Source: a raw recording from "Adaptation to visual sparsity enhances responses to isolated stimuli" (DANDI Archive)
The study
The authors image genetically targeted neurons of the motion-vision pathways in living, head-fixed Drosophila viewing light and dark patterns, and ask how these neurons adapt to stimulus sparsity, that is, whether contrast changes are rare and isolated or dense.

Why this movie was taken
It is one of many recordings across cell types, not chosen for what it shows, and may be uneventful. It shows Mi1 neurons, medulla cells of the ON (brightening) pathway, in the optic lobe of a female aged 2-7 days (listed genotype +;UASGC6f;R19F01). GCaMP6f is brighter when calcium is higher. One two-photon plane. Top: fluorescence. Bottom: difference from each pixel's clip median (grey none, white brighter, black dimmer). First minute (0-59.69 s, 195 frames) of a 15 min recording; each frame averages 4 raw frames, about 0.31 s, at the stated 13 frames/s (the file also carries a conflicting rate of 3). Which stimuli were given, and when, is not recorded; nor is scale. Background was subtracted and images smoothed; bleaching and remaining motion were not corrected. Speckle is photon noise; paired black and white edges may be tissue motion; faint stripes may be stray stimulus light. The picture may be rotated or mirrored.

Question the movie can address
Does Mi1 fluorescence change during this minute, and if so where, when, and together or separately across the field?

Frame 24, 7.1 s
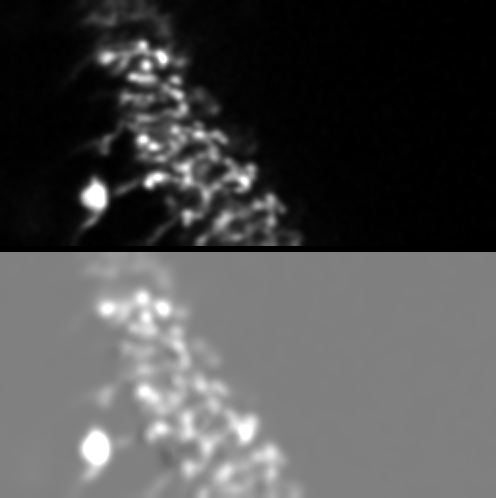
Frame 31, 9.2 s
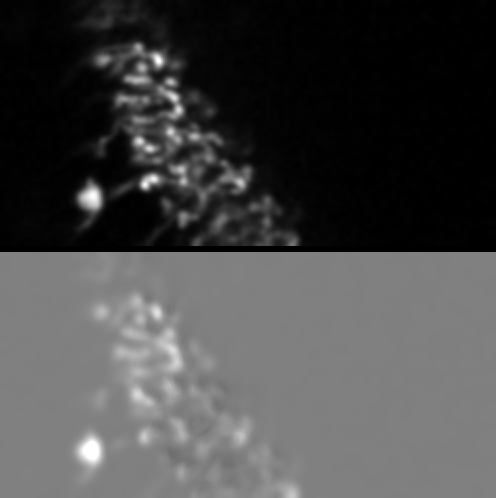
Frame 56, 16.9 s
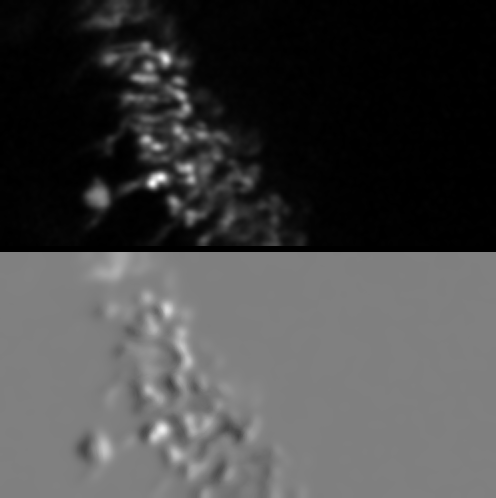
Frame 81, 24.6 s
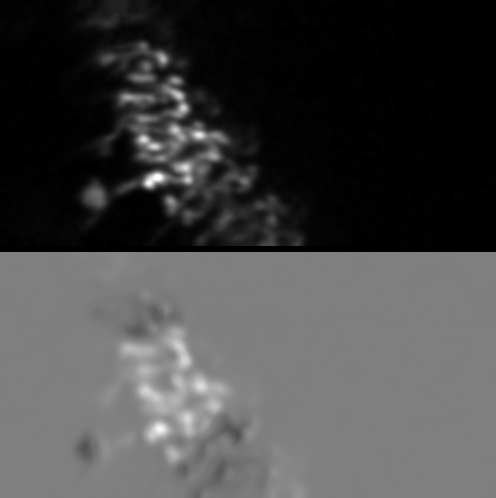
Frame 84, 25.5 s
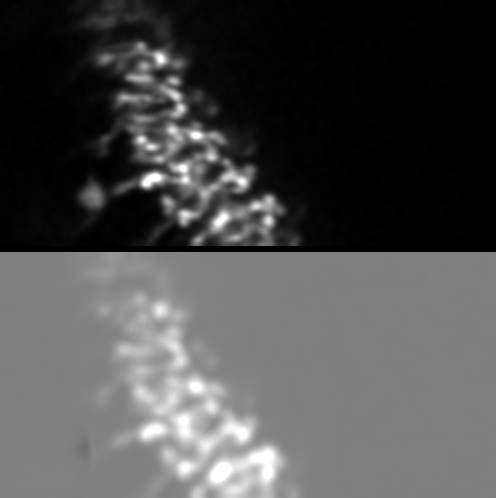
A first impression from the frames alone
Soma responds strongly to every fourth shared rise, although the arbors brighten at all of them. Seen: the soma rises strongly at 7.1, 31.1 and 55.1 s (24.0 s apart), moderately at 13.2 and 37.2 s, and hardly at 19.4, 25.5, 43.4 and 49.5 s. Its process follows it, and it stays high while arbors and the nearby fibre fall, so a simple gain or focus jump is a poor explanation. Inference: its column may see only some stimulus phases, its type may have different selectivity, or calcium may reach the soma only during strong drive. It probably does not own the visible arbors.

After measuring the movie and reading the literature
One cell body answers selected shared flashes only
In one fly's visual brain, nerve branches brightened together nine times in a minute, but one nearby cell body clearly joined only five of the nine, in an order (strong, medium, little, little) that repeated after 24 seconds for reasons this movie cannot settle.

The cause cannot be tested here. There is no stimulus log, no traced arbor for the soma, no static fluorophore and no second Mi1 soma. What follows is a solid observation on one cell in one fly, with an inferred explanation.

Seen: Mi1 arbors brighten together nine times in the minute, about every 6.0 s. A round profile left of the arbors, most likely a cell body, clearly joins five of nine. Its rises are 1.41, 0.67, 0.03, 0.22, then 1.28, 0.65, -0.02, 0.33, then 1.87 dF/F; 95% of non-event frames give less than 0.29. So the first segment is strong, the second medium, the third absent, and the fourth at the noise limit. The order repeats after 24 s (permutation p = 0.0008 to 0.0135 by measure), although the grouping was chosen after looking and covers two cycles and a third onset. The unsaturated process below the soma shows the same order; the neighbouring fibre is unrelated (r = 0.03).

In-plane motion, stray light and display clipping do not produce it: the order survives shift regression, the dark field does not change, and frame-wide processing cannot select one structure. Focus change in depth is unlikely but was not measured.

Against a strict 'every fourth event': the second segment also responds, and the soma rose 0.72 off the grid at 4.3 s, when the arbors rose too. Against 'the arbors brighten at all of them': 20 of 167 blocks are flat at both third-segment events, and one patch and one second fibre share much of the soma's order, though these are partly flat because already elevated, and respond weakly in the third cycle.

Inferred: the cell probably sees mainly the first two segments of a 24 s stimulus cycle, with its arbor outside the plane (about 60%). The arbor pattern minus the shared signal recurs best at 24.0 s. However, its between-event pattern repeats no better at 24 s than at 6 s, and the other Mi1 movie with this cadence shows no 24 s spatial repeat. No visible block predicts the soma beyond R2 0.53. A calcium gate before the soma, or another cell type, remains possible. In a Tm3 movie, 2 of 2 somata followed 12 of 12 arbor events, so skipping is not general, but Tm3 is not Mi1.

The source paper was not in the open collection; only its abstract was read. The nearest opened paper lists cell-body responses of C2/C3, not Mi1. What is left is one Mi1-line soma: real, and probably ordinary stimulus preference.

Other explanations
(1) Compartment filter: calcium reaches this soma only during strong drive in its own arbor; about 18%. For: 2 of 2 Tm3 somata are slower than arbors, and the soma joined the first, largest arbor event. Against: the Tm3 somata respond at 12 of 12 events, including small ones; threshold or low-pass of any visible block explains at most about half the variance; patch (144,144) is as high at 10-11 s as at events, with no soma rise. Needed test (single-cell labelling in a volume) cannot be run.
(2) Different cell type labelled by the driver; about 15%. For: no large between-event fluctuations; process leaves away from the arbors in this plane. Against: onsets in the same frames as Mi1 arbors. No marker; cannot be run.
(3) Focus, motion, gain or processing artefact; about 4%. Soma versus shift in 96 quiet frames r = 0.10 (x), -0.11 (y); the order survives shift regression. Against my reading: strong events often coincide with 1-3 px x shifts, and z motion cannot be measured from one plane without a static fluorophore.
(4) Chance order in nine events; about 3%: p = 0.0008-0.0135 soma, 0.0008-0.037 process, with post hoc grouping.

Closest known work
Nearest opened: PMC13211874, C2/C3 feedback neurons. Same: GCaMP6f two-photon imaging, Mi1 axon terminals responding to ON flashes, and a supplement caption listing C2/C3 responses by layer and in cell bodies (figure not seen). Differs / left as new: an Mi1-line soma joining 5 of 9 shared arbor events in a repeated order, in one cell.
PMC9884108 (opened in passages): non-spiking antennal-lobe neurons with spatially restricted calcium. Same: activity need not spread through a fly neuron. Differs: olfactory; no soma against arbor.
PMC8371135 (opened in passages): OFF-pathway contrast opponency; the passage seen only places Mi1 among the T4 inputs.
PMC5606228 (lead from memory): not in the open collection, not read.

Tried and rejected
Threshold or low-pass of visible blocks as the soma's source (best cross-validated R2 0.53). In-plane motion (r about 0.1; order survives regression). Stray light: a dark field patch changes by -0.17 to 0.20 raw units at events, soma by up to 301; the ring beside the soma by at most 8. Duplicate frames: 0 among registered frames. Display saturation: the unsaturated process shows the order.
Processing: rigid alignment, 4-frame averaging, 1 px smoothing and per-frame background subtraction act on the whole field, so they could not make one soma rise and another structure not; averaging blurs onset to 0.31 s and saturation lowers two peaks. Showing the first minute only limits the result to two cycles and could overstate regularity; start-up effects (4.3 s rise, largest first event) lie inside it.
Other Mi1 movies: no clear soma; in rec_16123727 global autocorrelation peaks at 12.3 s (0.79) and 24.3 s (0.77), so 24 s is not uniquely preferred, and the spatial pattern did not repeat at 24 s. Candidate L3 somata related poorly to arbors (r -0.32 to 0.15); identity uncertain, not used. The off-grid value at 54.46 s (2.5) is not counted: its window runs into the 55.1 s event.

